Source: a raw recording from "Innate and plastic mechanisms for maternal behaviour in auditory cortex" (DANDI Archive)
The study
The authors image calcium in excitatory or inhibitory neurons of the auditory cortex of female mice while playing pure tones, pup distress calls, or calls morphed to be faster or slower. They ask how much of the cortex's sensitivity to pup calls is innate, and how experience with pups and oxytocin shape it.

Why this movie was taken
It is one of many recordings collected to measure sound responses in mice with different pup experience; it was not chosen for what it shows and may be uneventful. The animal is a virgin female, 24 h after her first pup retrieval. Earlier, during co-housing with a mother and litter, slowed calls were played while her oxytocin neurons were inhibited with halorhodopsin. Here pure tones are played; their times and frequencies are not given. Two-photon imaging in vivo, one grey panel: synapsin-driven GCaMP6f in neurons, brighter as calcium rises with firing. The clip is an excerpt (raw frames 367-600 of 910), 232 frames over 59.14 s, about 0.26 s apart. Each frame is a 3-frame running mean (0.8 s), lightly smoothed, with fixed contrast, so brief events are blurred in time. Motion and bleaching are not corrected. Scale not recorded; the picture may be rotated or mirrored.

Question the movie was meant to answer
Which neurons in this field, if any, change their calcium signal during a period of tone playback, and when?

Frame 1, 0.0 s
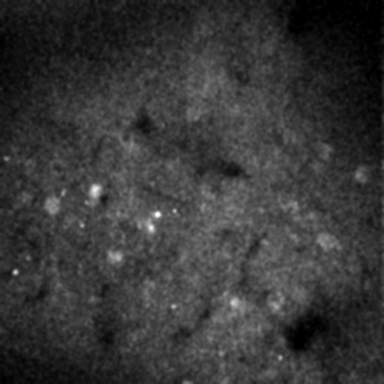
Auditory cortex neurons here carry GCaMP6f under the synapsin promoter, so excitatory and inhibitory cells can both report. When a neuron fires, voltage-gated channels admit calcium, the sensor binds it and brightens within tens to hundreds of milliseconds, then dims as pumps and exchangers clear the calcium. Tones reach these cells through the cochlea, brainstem, midbrain and auditory thalamus. In other recordings from mouse auditory cortex, pure tones drive a sparse, trial-variable subset of neurons, with inhibition limiting the response. This session probes which cells respond in a virgin that began retrieving pups a day earlier.

At the start most of the population looks quiet. The dense mesh of axons and dendrites gives a diffuse, moderate glow, and many cell bodies barely stand out from it or appear only as faint rings, as expected when the sensor sits in cytoplasm around a dim nucleus. About ten somata are brighter, some filled across the nucleus; they may be firing, or may simply hold more sensor or be unhealthy. The smallest, sharpest spots are probably processes or autofluorescent granules rather than somata. Blood vessels, which lack sensor, form the dark gaps and branching lines. One frame cannot separate activity from expression; only later rises and decays can.

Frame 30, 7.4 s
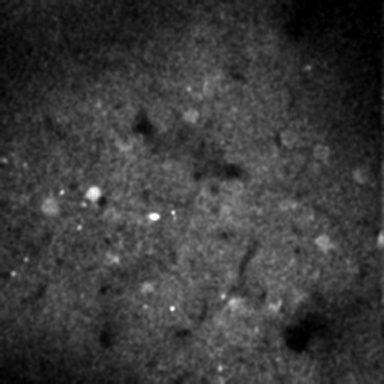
Most of the population stays quiet, and the largest apparent change comes from brain movement rather than firing. The bright body beside the central pair of spots shows at the start and again at 3.6 s, but not at 1.3-2.6 s or from 4.9 s on. Each time, vessel outlines and small spots shift or blur with it, so the tissue probably moved through the focal plane. My opening description therefore came partly from a displaced plane, and that body should not be counted as a calcium event.

Two changes are better candidates. A soma below and left of the central spots fades between 1.3 and 6.1 s, in similar focus, as calcium clearance after firing would produce. Near the large lower vessel, a cell brightens around 2.6 s and is dimmer by 4.9 s, possibly a brief burst, though it borders the 3.6 s movement. A soma emerging at the far edge may be rising or simply drifting into view. The persistently bright soma beside the small vessel shows no clear transient. Without tone times, none can be called a sound response.

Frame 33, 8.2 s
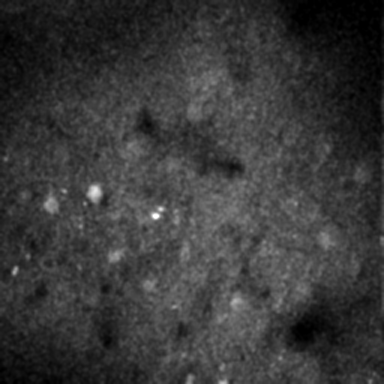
The brain has probably moved in depth again, so the microscope is now sampling a slightly different layer of neurons and processes; no convincing calcium event appears. Between 7.4 and 7.7 s a second compact body appears beside the brightest central spot, while the small spots near the lower vessels fade by 7.9 s. Over the same interval the thin capillary breaks up and several faint somata across the tissue soften or vanish. Firing could brighten individual neurons, but it would not alter sensor-free vessels or make scattered spots disappear together.

The new section is still present at 8.2 s, but each frame averages 0.8 s, so a jolt lasting a single scan would look this long; a longer posture shift cannot be told from it here. It also cuts the moderately bright soma left of the brightest one differently: its upper end now tapers, possibly into a dendrite, hinting at a pyramidal cell. The somata newly visible at the lower edge probably moved into view too. The brightest soma stays bright across the shift, suggesting high sensor content or sustained calcium rather than a transient.

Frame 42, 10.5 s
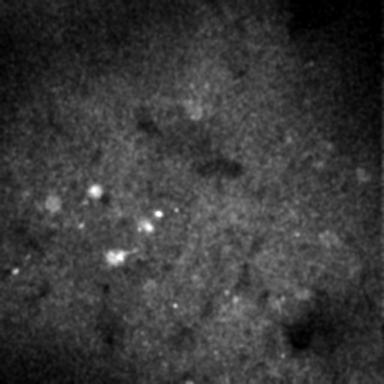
The neuron below and left of the central spots now gives the best candidate for a calcium rise. Its soma is dim at 8.7-9.2 s, brighter by 9.7 s and strongest at 10.5 s, while the brightest soma and its left neighbour stay nearly steady. The 8.7 and 9.7 s sections look alike around the central spots, so the first step is probably firing: spikes admit calcium faster than pumps clear it. Growth over a second suggests a burst or train rather than one spike, though averaging slows the apparent onset.

The later increase is less certain. By 10.2 s the body beside the central spot has returned, and a soma just below the candidate has faded, so the tissue has probably shifted in depth. The candidate's newly visible process, probably a dendrite, may have filled with calcium or simply entered focus.

The brain is moving repeatedly, in brief excursions. Without tone times, this rise cannot be tied to sound.

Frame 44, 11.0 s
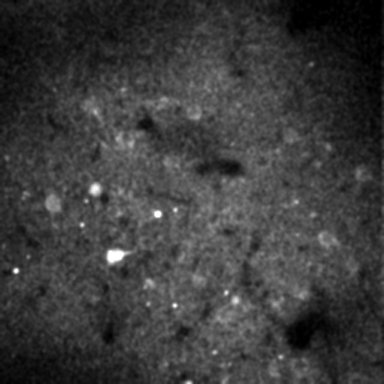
The neuron below and left of the central spots is probably still accumulating calcium, which strengthens the case for a real burst. Its soma brightens again by 10.8 s and at 11.0 s clearly outshines the formerly brightest soma, which stays nearly steady. The tissue has meanwhile returned close to its earlier plane: the body beside the central spot vanishes, the thin capillary reappears and small spots sharpen. Because this neuron was dim in a similar section at 8.7-9.2 s, displacement alone is now a poor explanation. Continued spiking probably brings calcium in faster than it is cleared, though sharper focus may add to the latest step. Its tapering process also persists, probably a dendrite loaded with calcium.

The vanished body went within one frame, too abruptly for GCaMP6f decay, so motion explains it. Faint somata and a thin process emerging near the upper vessel probably came into focus too. A tone link remains untestable.

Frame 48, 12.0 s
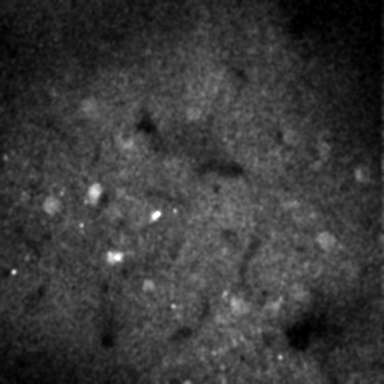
The neuron below and left of the central spots is probably clearing calcium after its burst. Its soma and tapering process stay bright to about 11.3 s, then dim slowly through 11.5 and 11.8 s, the process fading almost to nothing. Over those frames the ring-shaped somata, thin capillary and central spots change little, so a focus shift explains this early decline poorly. Slower or absent spiking would let pumps and exchangers outpace calcium entry. In a thin process, the high surface-to-volume ratio may speed clearance. With the rise from about 9.7 s, this makes the clearest transient so far; it has lasted more than two seconds and the soma is still well above its resting level at 12.0 s.

The last step, to 12.0 s, is less trustworthy. The brain has probably moved again: the capillary and small spots fade, while the central spot and the bright soma beside the small vessel both elongate. The candidate's two-lobed look may therefore reflect a new section.

Other neurites may share this activity. Fine processes by the upper-left vessel are bright at 11.0-11.3 s and mostly gone by 11.8 s, while a pale soma there fades more slowly. Partial refocusing remains possible, and sound-driven and spontaneous firing cannot be separated.

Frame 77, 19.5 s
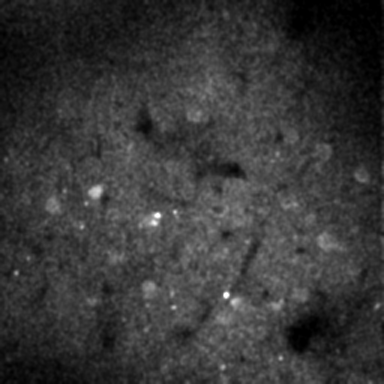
The neuron below and left of the central spots probably finishes clearing its burst, then may fire again weakly. Its soma is still bright at 12.0 s but much dimmer by 13.3 s and faint at 14.6 s. A modest plateau of raised signal from 12.5 to 13.8 s would fit some continued spiking while pumps and exchangers worked.

The soma brightens modestly by 15.9 s, peaks at 16.9 s and fades by 18.2 s, while the brightest soma and capillary hold fairly steady outside a brief shift at 16.1-16.6 s. That fits a smaller second burst, but a spot beside the lower vessel follows a similar course, so a slight depth change could contribute. The soma just below it looks brighter at 18.2 s, another weak candidate.

By 19.5 s the brain has clearly moved: the body beside the central spot returns, the capillary fades and the vessel-side spot sharpens. The candidate's near-disappearance then says nothing about its firing. Most other somata show no convincing transients.

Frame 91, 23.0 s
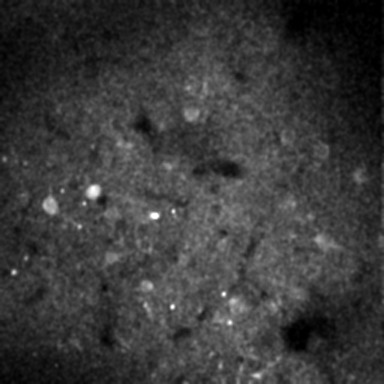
A second neuron, the soma left of the brightest one, now probably has its own calcium rise. It stays dim from 19.5 to 21.2 s, is much brighter by 21.8 s and remains bright at 23.0 s. The brightest soma, thin capillary and central spots look much the same at 21.2 and 21.8 s, so displacement explains the jump poorly. A burst of spikes is likely, with continued firing or slow clearance keeping calcium high. A fine process above the soma stands out at 21.8 s, probably a dendrite loaded with calcium, consistent with the pyramidal shape suspected earlier.

The earlier candidate reappears by 20.0 s, as the body beside the central spot vanishes, then shows no clear new burst. Its disappearance at 19.5 s was therefore probably mostly movement. Thin branching processes light up at the lower edge by 22.5 s; these could be active dendrites or axons, or neurites drifting into focus, since a new spot by 23.0 s suggests another small shift. A sound link remains untestable.

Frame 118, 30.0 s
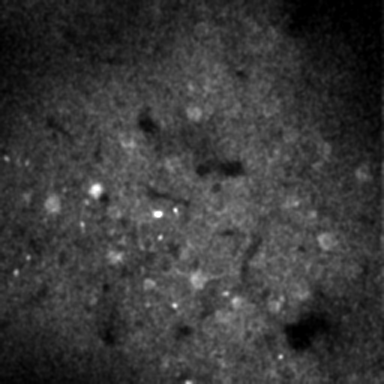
Three more neurons probably become active in turn, while the soma left of the brightest one clears its calcium. That soma dims by 23.6-24.1 s as the tissue shifts, and the neurites at the lower edge disappear with the shift. It is still dimmer at 27.6 s, when the vessels and central spots again resemble those at 23.0 s, so a real decline is likely.

A triangular soma at the far upper edge, shaped like a pyramidal cell, appears abruptly at 26.9 s and peaks by 27.4 s. The brain is displaced just then, but the cell fades gradually for over a second after the landmarks return, as calcium clearance would produce. A ring-shaped soma right of the upper vessels follows, rising from 27.1 s to a peak at 27.6 s and falling by 28.7 s. Its sensor-poor nucleus suggests a healthy cell, and nearby landmarks change little as it fades, so a brief burst fits. Two sharp spots below the central pair light up with it and fade slowly, perhaps active neurites.

By 30.0 s, a soma above the lower vessels lights up with fine processes on both sides, possibly a multipolar interneuron. Firing could load its soma and dendrites together, but movement may have brought it into focus. Whether its signal decays in a stable plane will help decide.

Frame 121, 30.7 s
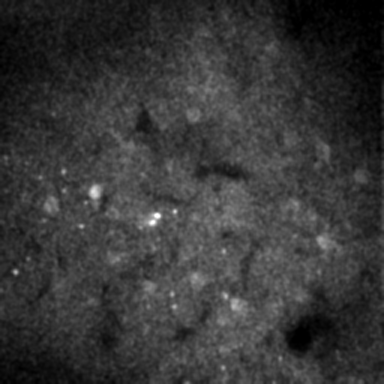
The brain has probably moved in depth again, so the possible interneuron's fading does not settle whether it fired. Its soma and the fine processes on both sides stay clear at 30.2 s, while the large vessels and capillary still look much as before. By 30.5 s the body beside the central spot has returned, the capillary has blurred and the upper vessel has changed outline. The neuron and its processes dim at this same step, along with the burst candidate below and left of the central spots and the soma left of the brightest one.

Calcium clearance could dim one neuron this fast, but it would not reshape vessels. The interneuron candidate dims further by 30.7 s, when the central landmarks look steadier, so some clearance may be hidden in the loss; the running average could also be spreading the movement over these frames. I would treat its appearance as a possible burst only. No new calcium rise stands out.

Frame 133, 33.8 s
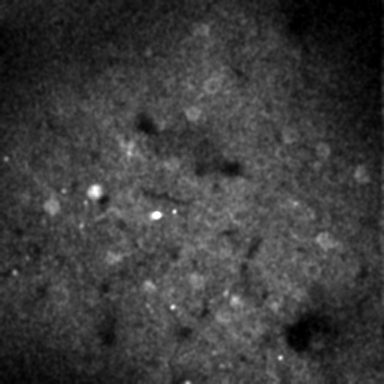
The population probably stays mostly quiet while the brain keeps moving through the focal plane. The body beside the central spot is gone by 31.2 s, partly returns at 33.3 s and vanishes again by 33.8 s, and the capillary sharpens and blurs over the same steps. The burst candidate below and left of the central spots softens at 31.7-32.3 s, then reappears as focus improves, so it shows no clear new burst.

The possible interneuron does not regain its bright soma and two-sided processes, even at 31.2 and 33.8 s when the capillary is clear again. That mildly favours a brief burst since cleared, though these planes may differ from the one at 30.2 s.

A patch with short, process-like extensions beside the upper-left vessel is brighter at 33.8 s than at 32.8 s, when the central landmarks look similar. It may be a cell starting to fire, but ring-shaped somata with sensor-poor nuclei sharpen elsewhere simultaneously, so refocusing is equally plausible.

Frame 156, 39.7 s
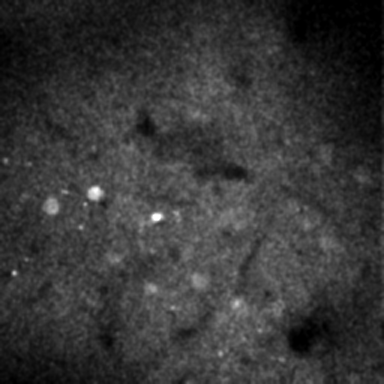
The neuron above the lower vessels probably fires a burst, which strengthens the case for the possible interneuron at 30 s, apparently the same cell. Its soma stays faint through 36.9 s, is slightly brighter at 37.6 s and stands out by 38.7 s with fine processes again on both sides. The capillary, vessels and central spots keep similar outlines from 37.6 to 38.7 s, so calcium entry into soma and dendrites explains this better than refocusing. The two-sided processes still fit a multipolar cell without proving its type.

The soma left of the brightest one also brightens between 36.9 and 37.6 s and stays raised at 38.7 s, probably a second burst. The patch beside the upper-left vessel alternates with a ring-shaped outline, which favours a shifting section through a cell over firing.

By 39.7 s the brain has moved: the capillary blurs and many somata fade together. The possible interneuron's dimming therefore mixes clearance with displacement.

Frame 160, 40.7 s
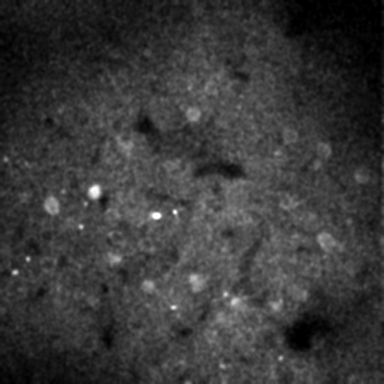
The neurons probably did not fire together here. The brain is settling back toward an earlier depth, and resting cells are coming back into the focal plane. A ring-shaped soma above the upper vessels firms up from 39.9 to 40.5 s, and several pale somata on the right emerge with it. Over the same steps the sensor-free capillary reappears and the upper vessel regains its curved outline, which calcium cannot explain. The rings, bright cytoplasm around dim nuclei, suggest healthy cells near baseline. Their return supports reading the shared fading at 39.7 s as displacement.

The small spot beside the central one goes from a short streak at 39.9 s to a sharp dot with a faint tail, probably a neurite crossing the plane obliquely. A soma among the lower cells gains one brighter lobe by 40.7 s; uneven brightening during refocusing is weak evidence of firing. The brightest soma stays nearly steady, and no convincing calcium transient stands out.

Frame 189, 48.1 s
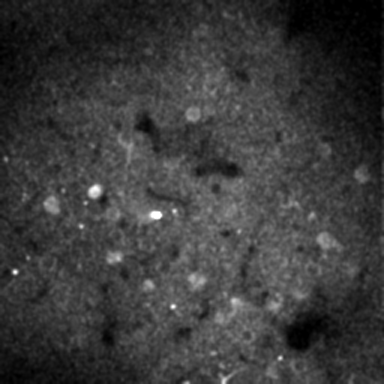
Three neurons fire in overlapping bursts, the strongest in the cell left of the brightest soma, whose calcium transient is the clearest so far. A ring-shaped soma above the upper vessels goes first: it stands out by 42.2 s, peaks at 42.8 s and fades by 43.8 s. The multipolar-looking neuron above the lower vessels rises from 41.7 s, dips, then peaks at 43.8 s with one dendrite lit.

The soma left of the brightest one is still dim at 42.5 s, but by 43.3 s it outshines its neighbour, with fine neurites lit above, below and toward the central spots. The capillary, vessels and small spots change little between those times, so calcium entry explains these jumps. The upward process with thinner ones below fits a pyramidal neuron, though one may be its axon. By 44.5 s it has dimmed sharply, and by 45.6 s it is near baseline. The tissue shifts meanwhile, blurring the capillary, but the soma is still dim at 48.1 s when the landmarks return, so clearance is real. Overlap suggests shared drive, though the onsets differ by up to a second and chance is possible.

A branched neurite lights up again at the lower edge by 48.1 s. Activity is possible, but so is refocusing, as with the process below the upper-left vessel patch, which comes and goes with the shifts.

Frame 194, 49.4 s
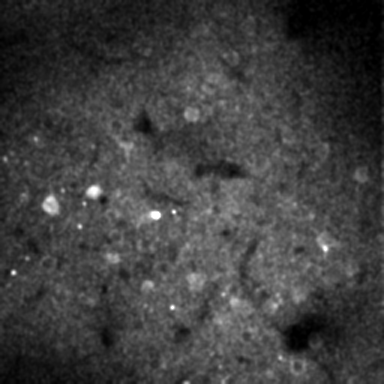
The neuron left of the brightest soma probably fires again as the surrounding network starts to brighten. Its soma is at its resting level at 48.4 s, starts to brighten by 48.6 s and climbs through 49.4 s, with short tapers above and below where processes leave the cell body. A climb over about a second suggests a spike train loading calcium faster than it is cleared, though averaging slows the apparent onset. The rise is weaker than the 43.3 s burst, with no long neurites lit.

The diffuse glow of axons and dendrites also rises, to about 10% above its usual level by 49.4 s, as many neurites gaining calcium together would produce. A sharp spot on the pale soma at the right climbs over the same second, so it may be an active neurite rather than one entering focus.

Slow depth drift also contributes: the brightest soma flattens, a vessel branch lengthens and a ring-shaped soma emerges below the large vessel, while the branched neurite at the lower edge fades.

This neuron's last three rises began five to six seconds apart, which could reflect repeated tones or chance; only the tone times could decide.

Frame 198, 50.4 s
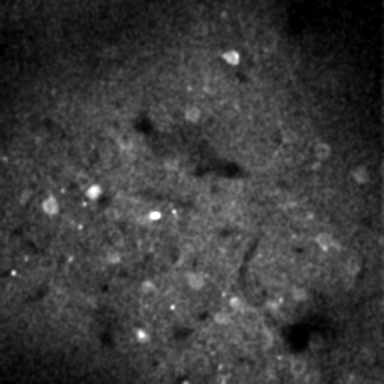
Axons, dendrites and several cell bodies become active together, the nearest thing to a shared network response so far. The diffuse neuropil glow brightens across almost the whole field, reaching about 14% above its usual level at 49.7 s, and is nearly back by 50.4 s. The brightest soma barely changes and the dark interior of the upper vessel does not brighten, so a change in illumination explains it poorly; many neurites probably gained calcium at once.

Three somata follow within about a second. A cell well above the upper vessels, only a faint ring at 49.4 s, brightens abruptly by 49.7 s and peaks at 50.2 s, its dim nucleus becoming less distinct and a short taper, probably a dendrite base, showing on one side. A cell toward the lower edge, well below the central spots, rises with it and softens slightly by 50.4 s. A ring-shaped soma below the large vessel rises more weakly and later, and drift may add to it.

Meanwhile, the soma left of the brightest one dims, probably clearing calcium after a brief burst, though the upper vessel changes outline in the later frames. Common auditory input could drive such an event, but so could an arousal change or movement of the animal.

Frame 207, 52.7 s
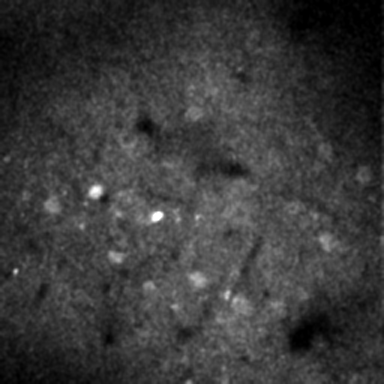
The multipolar-looking neuron above the lower vessels, a possible interneuron, probably fires another burst just as the cells active at 50 s quieten. Its soma is faint at 51.2 s, bright by 51.7 s and still bright at 52.2 s, with thin processes on both sides. The central spots and capillary at 52.0 s resemble those at 50.4 s, when this soma was already visible but dim, so calcium entry explains the rise better than refocusing. The recurring two-sided processes suggest dendrites loading along with the soma, though a new spot beside the central pair shows the plane is not identical.

The lower-edge cell dims markedly by 50.7 s, while the cell well above the upper vessels fades more gradually back to a ring by 51.2 s, and the ring-shaped soma below the large vessel fades over the next second. The diffuse neuropil glow is already back to its usual level. Clearance after short bursts fits all of these, but the cells' complete loss afterward may include drift.

By 52.7 s the brain has clearly moved: the central spot tilts, the capillary straightens and fine detail blurs, so the possible interneuron's dimming is ambiguous.

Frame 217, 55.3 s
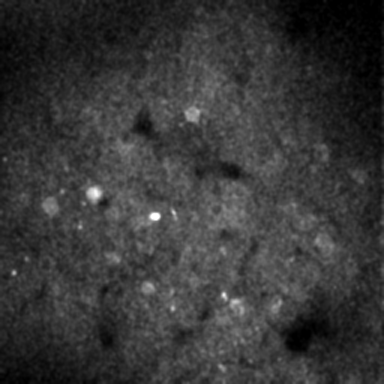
The multipolar-looking neuron above the lower vessels, the possible interneuron, is probably clearing calcium after its burst. Its soma is still bright at 53.3-53.5 s, dimmer by 54.5 s, faint at 54.8 s and nearly lost at 55.3 s. The central spots, capillary and spot beside the lower vessels look much alike at 53.5 and 54.5 s, so pumps and exchangers outpacing calcium entry explain that part better than displacement. Elevated calcium therefore outlasted 52.7 s, and the dimming I noted then was probably mostly movement. The neuron below and left of the central spots also weakens between 53.5 and 54.5 s, but less convincingly.

Another neuron, the round cell just above the upper vessels and not the one active at 50 s, may be starting to fire: it is pale at 54.8 s and clearly brighter, with a filled-in nucleus, at 55.3 s. However, the capillary fades and the central companion spot becomes a streak at that step, so a depth shift could contribute. Whether it keeps rising in a stable plane will decide.

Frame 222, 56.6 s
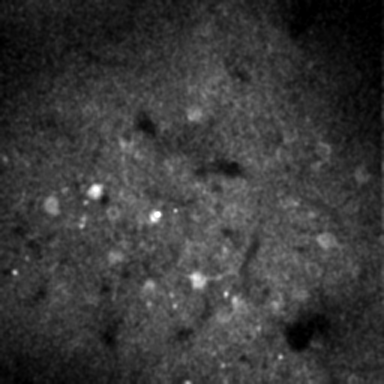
Two neurons probably fire in turn. The round cell just above the upper vessels peaks at 55.6-55.8 s at about twice its usual contrast with its surroundings, its nucleus filled in and a small bright spot beside it, then is nearly back to its usual level by 56.1-56.3 s. The tissue landmarks change no more than usual from 55.8 to 56.1 s, so quick clearance after a short burst explains its fall better than displacement.

The multipolar-looking neuron above the lower vessels, the possible interneuron, then fires again. Its soma is nearly lost at 55.3 s, faint by 55.6-55.8 s, then climbs through 56.1 and 56.3 s to rival the brightest soma by 56.6 s, with a thin process, probably a dendrite, lit toward the capillary. The capillary changes little after 55.8 s, and the neighbouring somata do not brighten comparably, so calcium entry is the likelier cause. Still, the central spot becomes two-lobed and a small ring-shaped soma emerges beside it, so a gradual depth shift probably adds to the rise.

The order could reflect shared drive or simple chance; the round cell did not brighten before the multipolar neuron's burst near 52 s, so no fixed sequence is established.

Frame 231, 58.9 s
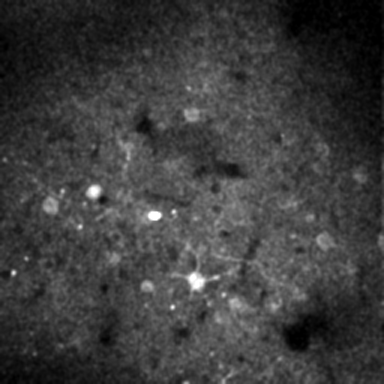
The multipolar-looking neuron above the lower vessels probably clears one burst and then fires its strongest yet. Its soma is bright at 56.8 s but clearly dimmer by 57.3 s, while the capillary and central spots barely change, so this decline is probably calcium clearance. It stays low through 58.4 s, with one process faintly visible, then by 58.9 s outshines the formerly brightest soma. Several dendrites radiate from it, and a branching neurite, possibly its own, crosses the nearby capillary. Calcium entry during a spike train best explains this jump, since neighbouring somata do not brighten comparably.

A small depth shift may add to it: the capillary blurs slightly, and fine processes emerge by the upper-left vessel patch. The branched lower-edge neurite also returns, from about 58.1 s.

I leaned too far toward an interneuron: if the plane parallels the cortical surface, a pyramidal cell's basal dendrites would also radiate this way. Without tone times, the burst cannot be called sound-driven.

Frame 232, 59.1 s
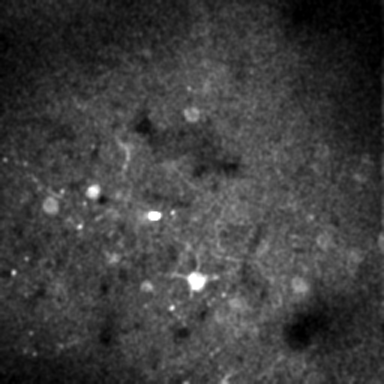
The multipolar-looking neuron above the lower vessels is probably still accumulating calcium as the clip ends. Between 58.9 and 59.1 s its soma brightens further and fills evenly, while the central spots, the formerly brightest soma and its left neighbour barely change. Continued spiking fits best, though a small depth shift may contribute, and the decay is not captured.

On the far side of the capillary the tissue has probably shifted in depth. One pale soma fades as another emerges beside the large lower vessel, and the outer part of the neurite crossing the capillary disappears. Its loss while the soma brightens suggests that it left the plane rather than cleared calcium. The sharper process by the upper-left vessel patch is probably refocusing too.

Across the clip, a small set of neurons fired, this one and the soma left of the brightest one repeatedly. Some bursts stood alone, but others overlapped near 27, 38 and 43 s, and a brief neuropil brightening near 49.7 s came with several somata. Sparse somatic activity fits auditory cortex, but without tone times sound-driven and spontaneous firing cannot be separated.

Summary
Neurons in this virgin female's auditory cortex carry GCaMP6f: spikes admit calcium, the sensor brightens, then pumps and exchangers clear the ion. Most cell bodies stayed quiet while a small set fired, sometimes alone and sometimes overlapping. The neuron below and left of the central spots rose from 9.7 s, peaked near 11 s and was faint by 14.6 s. The soma left of the brightest one rose from 21.5, 37.6, 42.8 (strongest, with neurites lit) and 48.6 s. The multipolar neuron above the lower vessels was possibly active at 30 s, then peaked near 38.4, 43.8, 52.0 and 56.8 s and was brightest at 58.9-59.1 s, its dendrites loading too. Single transients appeared in a triangular cell at the upper edge (27 s), two ring-shaped cells (27.6 and 42.8 s) and a round cell just above the upper vessels (55.6 s). Near 49.7 s the diffuse neuropil brightened about 14% across the field for roughly a second, and two distant somata, probably three, followed. The brain moved repeatedly in depth, often for a single scan, so neurons entered and left focus. Only changes with steady vessels and landmarks are good evidence of firing. The brightest soma stayed nearly steady, suggesting high sensor content or sustained calcium.

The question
Partly. The movie shows which neurons probably changed calcium and when, but not whether tones caused it. The best-supported events are the soma left of the brightest one at 43.3 s, cleared by 45.6 s; the neuron below and left of the central spots at 10.5-11.8 s; the cell well above the upper vessels and the lower-edge cell, both peaking at 50.2 s; the ring-shaped cells at 27.6 and 42.8 s; and the multipolar neuron at 38.4, 43.8, 52.0 and 58.9-59.1 s. The triangular cell at 27 s and the round cell at 55.6 s are slightly weaker because their onsets overlap tissue movement. The neuropil brightening at 49.7 s is the best candidate for a network-wide response. Without tone times, or a comparison period without sound, driven and spontaneous firing cannot be separated; uncorrected movement may hide small responses.

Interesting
1. The multipolar neuron fired repeatedly in the second half, ending with its brightest event and several lit dendrites. Its drive or excitability may have increased, or drift may have centred it in the plane. I am confident it fired, but unsure of a trend or its cell type. Motion-corrected traces from all 910 frames, a structural marker and interneuron labelling would test this.

2. The soma left of the brightest one began its later rises near 37.6, 42.8 and 48.6 s, five to six seconds apart. Repeated tones or a slow intrinsic rhythm could do this; with only two such intervals, chance is likely enough. The multipolar neuron rose within about a second of it near 38 and 43 s, which hints at shared drive. Aligning onsets to the tone log and to silent periods would decide. Low confidence.

3. At 49.7 s neuropil brightened across the field, starting before the somata that peaked near 50.2 s. Synchronous input to many axons and dendrites, from sound, arousal or the animal's movement, could do this; the steady vessel interior and brightest soma argue against an illumination change. I am fairly confident that it is real and unsure of its cause. Repeat-trial alignment, with pupil and locomotion recorded, would separate these.

